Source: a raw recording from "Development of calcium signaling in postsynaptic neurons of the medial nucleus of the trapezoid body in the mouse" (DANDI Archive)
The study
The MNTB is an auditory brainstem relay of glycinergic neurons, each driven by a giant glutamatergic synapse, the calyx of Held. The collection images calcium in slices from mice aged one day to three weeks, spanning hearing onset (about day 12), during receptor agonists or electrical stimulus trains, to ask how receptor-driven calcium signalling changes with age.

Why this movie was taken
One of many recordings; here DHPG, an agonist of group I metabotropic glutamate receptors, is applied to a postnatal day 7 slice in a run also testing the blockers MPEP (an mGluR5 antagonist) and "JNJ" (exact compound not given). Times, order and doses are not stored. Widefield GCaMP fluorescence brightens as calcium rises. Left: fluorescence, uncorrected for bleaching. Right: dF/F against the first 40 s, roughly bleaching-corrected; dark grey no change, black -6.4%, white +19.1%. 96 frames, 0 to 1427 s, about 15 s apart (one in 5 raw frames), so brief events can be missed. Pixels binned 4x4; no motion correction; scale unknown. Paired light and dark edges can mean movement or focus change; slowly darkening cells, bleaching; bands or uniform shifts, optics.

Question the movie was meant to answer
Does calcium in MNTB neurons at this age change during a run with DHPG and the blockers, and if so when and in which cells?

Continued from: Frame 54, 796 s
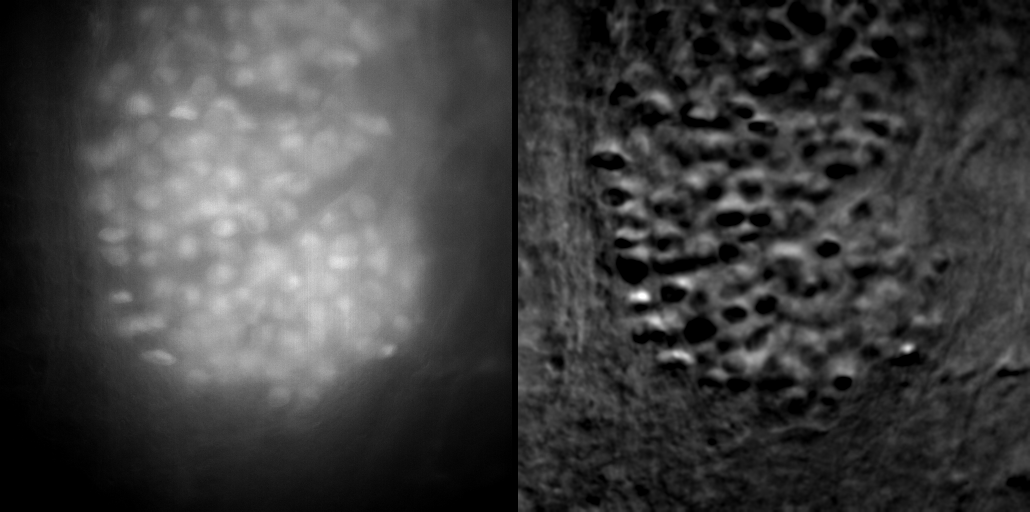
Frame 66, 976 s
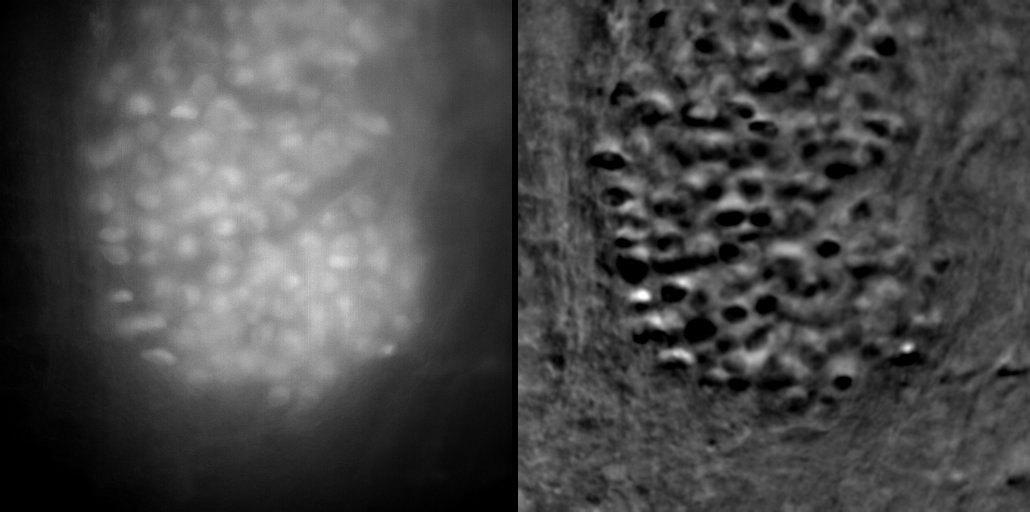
The MNTB neurons show no shared calcium change from 796 to 976 s. Most somata keep the same dark centre and light margin, so neither a sustained group I receptor response nor a lasting fall after blocker is evident. The exception is the neuron in mid-nucleus that was intermittently active earlier: it brightens by little more than 1% at 856 s and is back by 886 s, a small and probably spontaneous event. Many somata sit near or below the floor of the dF/F scale, so a rise of a few percent could be hidden. A strong store release across the population should still show, unless it was brief enough to fall between samples.

The two presumed dead neurons have now stayed dark for about 750 and 450 s, which fits permanent loss of indicator, and no third neuron shows an abrupt loss. The soma beyond the first keeps its bright margin; in raw fluorescence it is a sharply outlined cell where there was only a blur at the start, which favours a change of focus over raised calcium.

The ends of the field darken and recover repeatedly, most deeply at 916 s, but the weakly labelled surroundings follow, so this is fluctuating illumination and not synchronous calcium oscillation.

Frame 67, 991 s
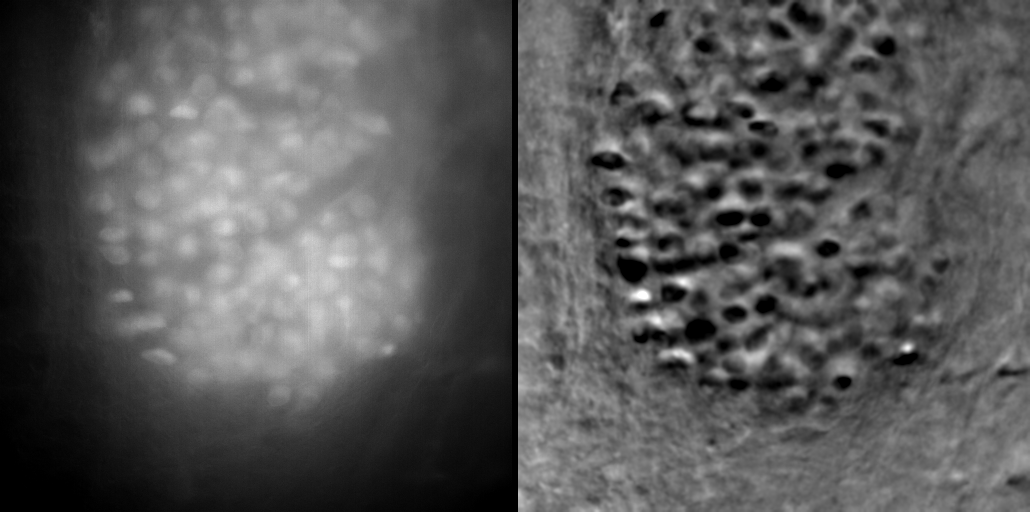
The MNTB neurons did not visibly change their calcium between 976 and 991 s. Each soma keeps its dark centre and light margin and none fills in, so there is still no sign of mGluR1 or mGluR5 releasing stored calcium across the nucleus. The two presumed dead neurons stay at the floor of the dF/F scale, and the soma beyond the first keeps its bright margin without spreading.

The weakly labelled tissue around the nucleus brightens smoothly by 3-4% and the nucleus by about 1.5%, with the fibre texture unchanged. The contrast of the somata against the tissue between them drops slightly, the opposite of what somatic calcium entry would do. The gain is therefore mostly a background glow laid over cells and tissue alike, like the one from about 150 to 466 s. Axons or glia gaining calcium should stand out as individual processes or cells. Three other DHPG-plus-blocker runs also show a second such rise late in the recording, so it may mark another solution change, possibly a second agonist application. If so, the neurons meet it without a visible response.

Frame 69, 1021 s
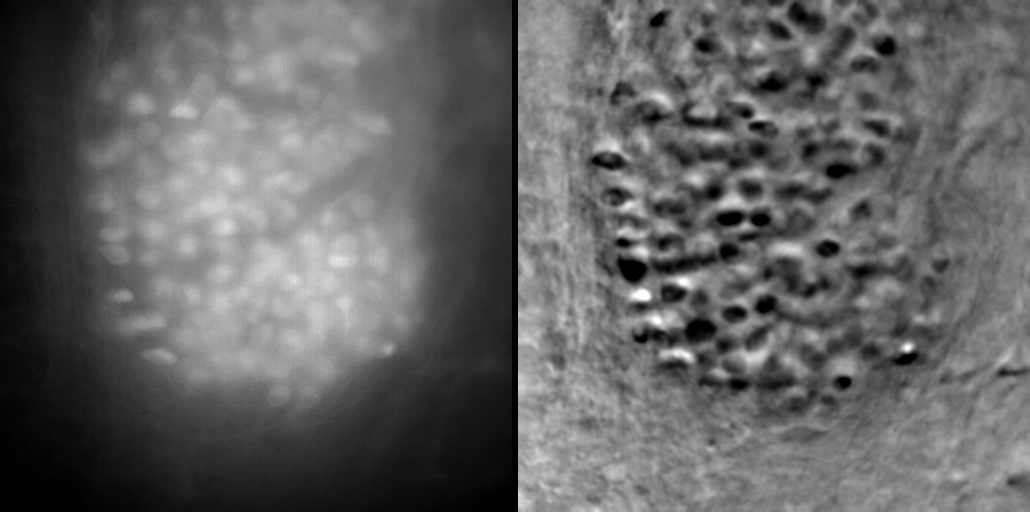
The MNTB neurons did not visibly change their calcium between 991 and 1021 s. Each soma keeps the same dark centre and light margin through all three samples and none fills in, so neither mGluR1 nor mGluR5 is visibly driving a sustained calcium release across the nucleus. The two presumed dead neurons stay at the floor of the dF/F scale, still without a neighbour following them, and the soma beyond the first keeps its bright margin unchanged.

The weakly labelled tissue around the nucleus goes on lightening at both 1006 and 1021 s, by a further 2-3%, on both flanks and beyond the end of the nucleus, without any fibre or cell standing out; the nucleus gains about 1.5%. A calcium rise in axons or glia would probably be patchy, so added background light remains the likelier source. If this rise marks agonist entering the bath, blocked or weakly coupled receptors would explain the quiet; if it does not, the agonist may simply be absent. At about 17 minutes the movie still cannot tell these apart.

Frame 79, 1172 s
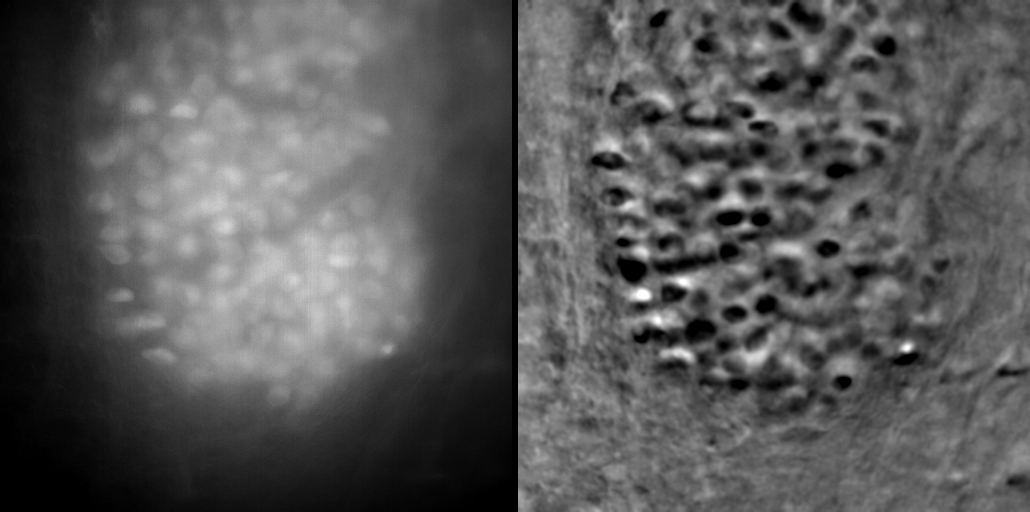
The MNTB neurons show no visible calcium change from 1021 to 1172 s. Each soma keeps the same dark centre and light margin and none fills in, so there is no sustained store release or entry attributable to mGluR1 or mGluR5. No group of cells loses signal together either, as might happen if a blocker ended ongoing receptor activity. With no earlier response to suppress, this quiet cannot show whether MPEP or JNJ is working.

The two presumed dead neurons stay at the floor of the dF/F scale, now for about 950 and 650 s. No third neuron follows them, so the surviving population appears stable, although this does not prove that every cell is healthy.

The background glow over the weakly labelled surroundings stays raised, apart from a brief dip at 1051 s, through 1157 s and begins to fall at 1172 s. Its fibre pattern is unchanged. A lightening that starts and ends smoothly, without outlining a process or cell, supports a change of background light, perhaps with the bath solution, over calcium shifts in axons or glia.

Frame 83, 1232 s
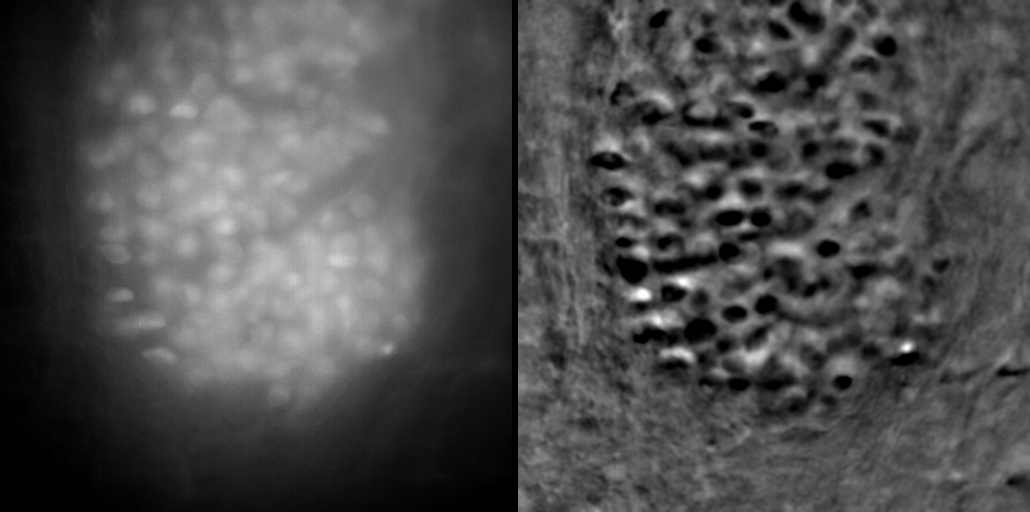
The MNTB neurons show no visible calcium change from 1172 to 1232 s. Each soma keeps its dark centre and light margin at every sample and none fills in, so mGluR1 and mGluR5 are not visibly driving store release or calcium entry that lasts long enough to be sampled here. Sparse, brief transients remain possible.

The two presumed dead neurons stay at the floor of the dF/F scale with unchanged outlines, now for about 1010 and 710 s, and no third neuron follows. The bright-margined soma beyond the first also holds steady, which still fits displacement better than an evolving calcium load.

The weakly labelled tissue flanking and beyond the nucleus is darker by 1232 s, but its fibre texture is intact and no single process or cell stands out. Probably less stray light is reaching this dim tissue, so the fall is not evidence that a blocker lowered resting calcium in axons or glia.

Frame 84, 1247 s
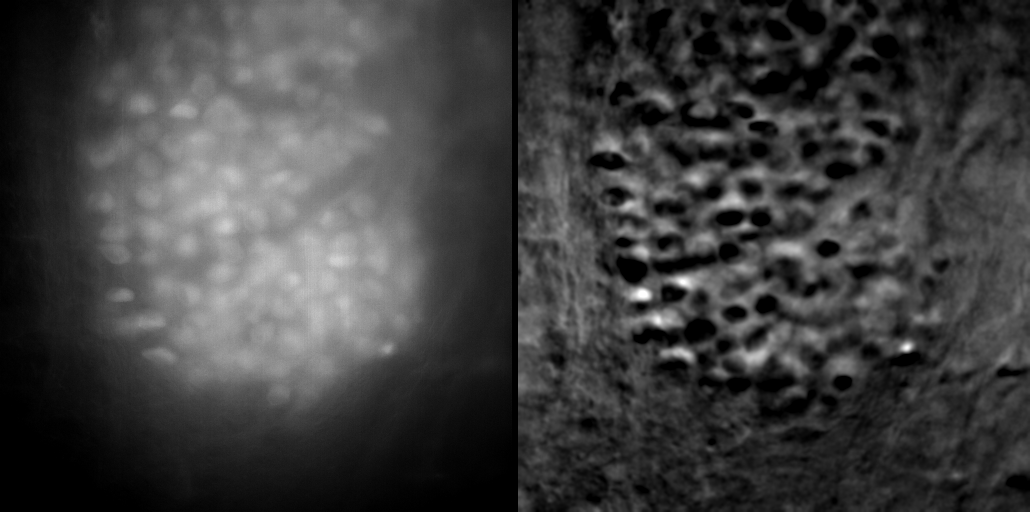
The MNTB neurons did not visibly change their calcium between 1232 and 1247 s. Neurons in mid-nucleus keep the same dark centres and light margins and none fills in, so mGluR1 and mGluR5 still show no sustained store release or calcium entry. The two presumed dead neurons stay at the floor of the dF/F scale, and no third neuron clearly follows them.

Somata at both ends of the nucleus look as if they lost calcium, several merging into larger dark patches, but the weakly labelled tissue around them darkens too. A fall in neuronal calcium, for instance after a blocker, would not be expected to spread smoothly across cells and fibre tracts at both ends while sparing the middle, so this is the uneven illumination seen at 481, 796 and 916 s. More of these end neurons now sit at the floor of the scale, so a small response or a new loss of indicator there could be hidden until the light recovers.

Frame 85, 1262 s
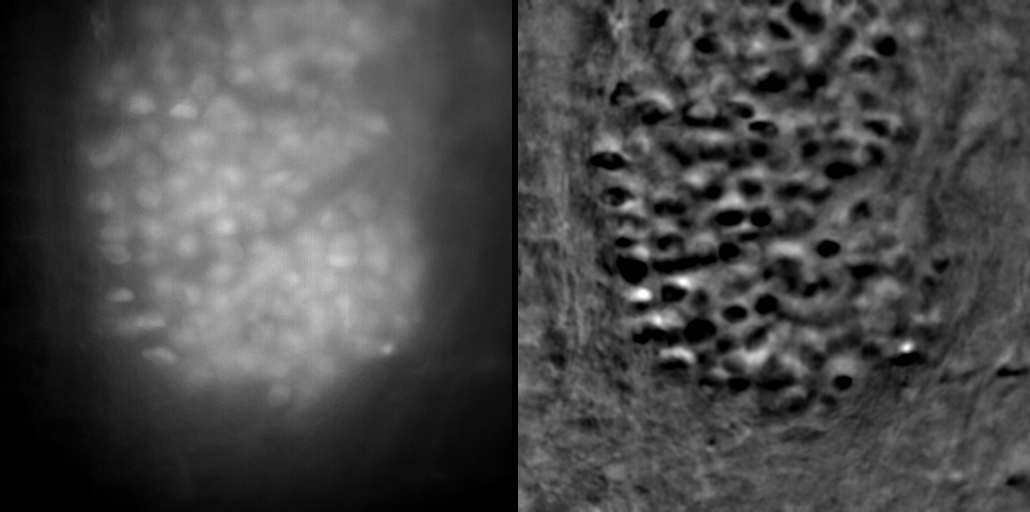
The MNTB neurons did not visibly change their calcium between 1247 and 1262 s. Somata at both ends of the nucleus return toward their earlier level, and the merged dark patches separate again into individual cells. The weakly labelled tissue around them recovers by a similar amount, so this is even illumination returning and not calcium entry, store release or washout of a blocker. It supports the optical reading of the 1247 s dip.

With that masking lifted, no end neuron fills in and none shows an obvious new whole-cell loss of indicator, although somata still at the floor of the dF/F scale could hide a small change. Mid-nucleus neurons keep the same dark centres and light margins, and the two presumed dead neurons remain dark. At 21 minutes, a sustained response through mGluR1 or mGluR5 is still not visible, and brief transients between samples remain untested.

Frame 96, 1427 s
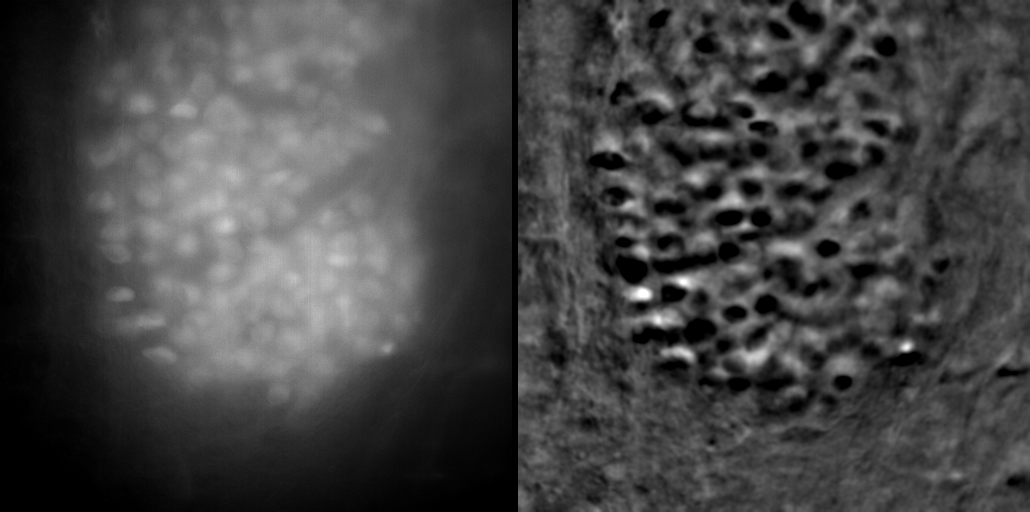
The MNTB neurons end the run quiet, with no visible calcium change from 1262 to 1427 s. Each soma keeps its dark centre and light margin and none fills in. The weakly labelled surroundings vary slightly and smoothly, which is optical and not axonal or glial calcium. The dF/F correction pulls each region toward zero at the end, so a slow change in resting calcium over the whole run could not be seen.

For the run as a whole, two neurons give convincing calcium changes. One at the edge rose slowly until about 120 s and then probably died. One in mid-nucleus fluctuated by 1-3% between about 75 and 555 s, with a last small rise at 856 s. A second neuron abruptly lost its signal between 496 and 541 s. Many living somata also end at the scale's floor, only 6.4% below baseline, but they got there gradually, so this sudden loss is probably death as well.

No sustained, population-wide response to DHPG is visible, including during the two periods of raised background glow that may mark solution changes. Group I receptors may couple weakly to somatic calcium at this age, MPEP or JNJ may have blocked them, or transients may have fallen between samples. Without drug times, the movie cannot choose between these or show whether the blockers worked.

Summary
MNTB principal neurons relay auditory input as glycinergic inhibition. DHPG should activate mGluR1 and mGluR5, which normally release stored calcium through Gq and IP3, often followed by calcium entry. In this run the population showed no sustained shared rise from 0 to 1427 s.

One neuron at the nucleus edge brightened slowly from the first minute to about 7% above baseline at 105-120 s. It was back to its starting level by 165 s, reached the dF/F floor by 225 s and never recovered; only a faint disc remains in raw fluorescence. Calcium overload followed by membrane failure and indicator loss is probable. A second soma lost its signal abruptly between 496 and 541 s, without a prior rise; others reached the floor only gradually. A third neuron, in mid-nucleus, rose and fell repeatedly by 1-3% between about 75 and 555 s, probably spontaneously.

Elsewhere somata blurred and developed paired edges as the tissue drifted and defocused throughout. A smooth background glow was raised from about 150 to 451 s and from 991 to 1157 s. It added roughly similar light to labelled and weakly labelled tissue, so it is probably not GCaMP reporting calcium.

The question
The movie answers this partly. Calcium probably rose in one edge neuron (until about 120 s) and fluctuated in one mid-nucleus neuron (peaks near 105, 195, 270, 376, 496 and, smaller, 856 s). No nucleus-wide, sustained response is visible; the 496, 1021 and 1427 s frames show dark centres and light margins rather than somata filling in together. This cannot exclude brief transients between samples, small rises below the clipped floor, changes masked by movement and defocus, or slow shifts removed by the bleaching correction. None of the single-cell events can be attributed to DHPG, because drug times are missing. With no response to suppress, the movie cannot show whether MPEP or JNJ worked, or whether receptors couple weakly at P7.

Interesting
1. The edge neuron's slow rise before permanent signal loss could be calcium overload in a slice-damaged cell. In neonatal slices, trauma produces calcium-loaded, dying neurons (PMC11232372). Confidence is good for the sequence and low for the cause, but the rise began before the first background glow. Propidium iodide, z-stacks and vehicle-only runs would separate death, displacement and drug toxicity.

2. The two periods of glow recur at broadly similar times in three other DHPG-plus-blocker runs (P7-P8), and one of two DHPG-only runs at P21 shows a single one. They may mark solution changes, perhaps two agonist applications; confidence is moderate that they follow the protocol and low for the cause. If so, somata stayed quiet through both. Drug logs and imaging the solutions without tissue would decide. Bright margin somata, by contrast, sharpen in raw fluorescence as they brighten, so they are probably coming into focus.

3. The mid-nucleus neuron's fluctuations stand out while its neighbours stay flat. Confidence is high that the signal changes and moderate that it is calcium; at one sample per 15 s its true rhythm is unknown. It was active before the first glow, so DHPG need not drive it. Faster imaging with tetrodotoxin or store depletion would show whether firing or IP3-dependent release is responsible.

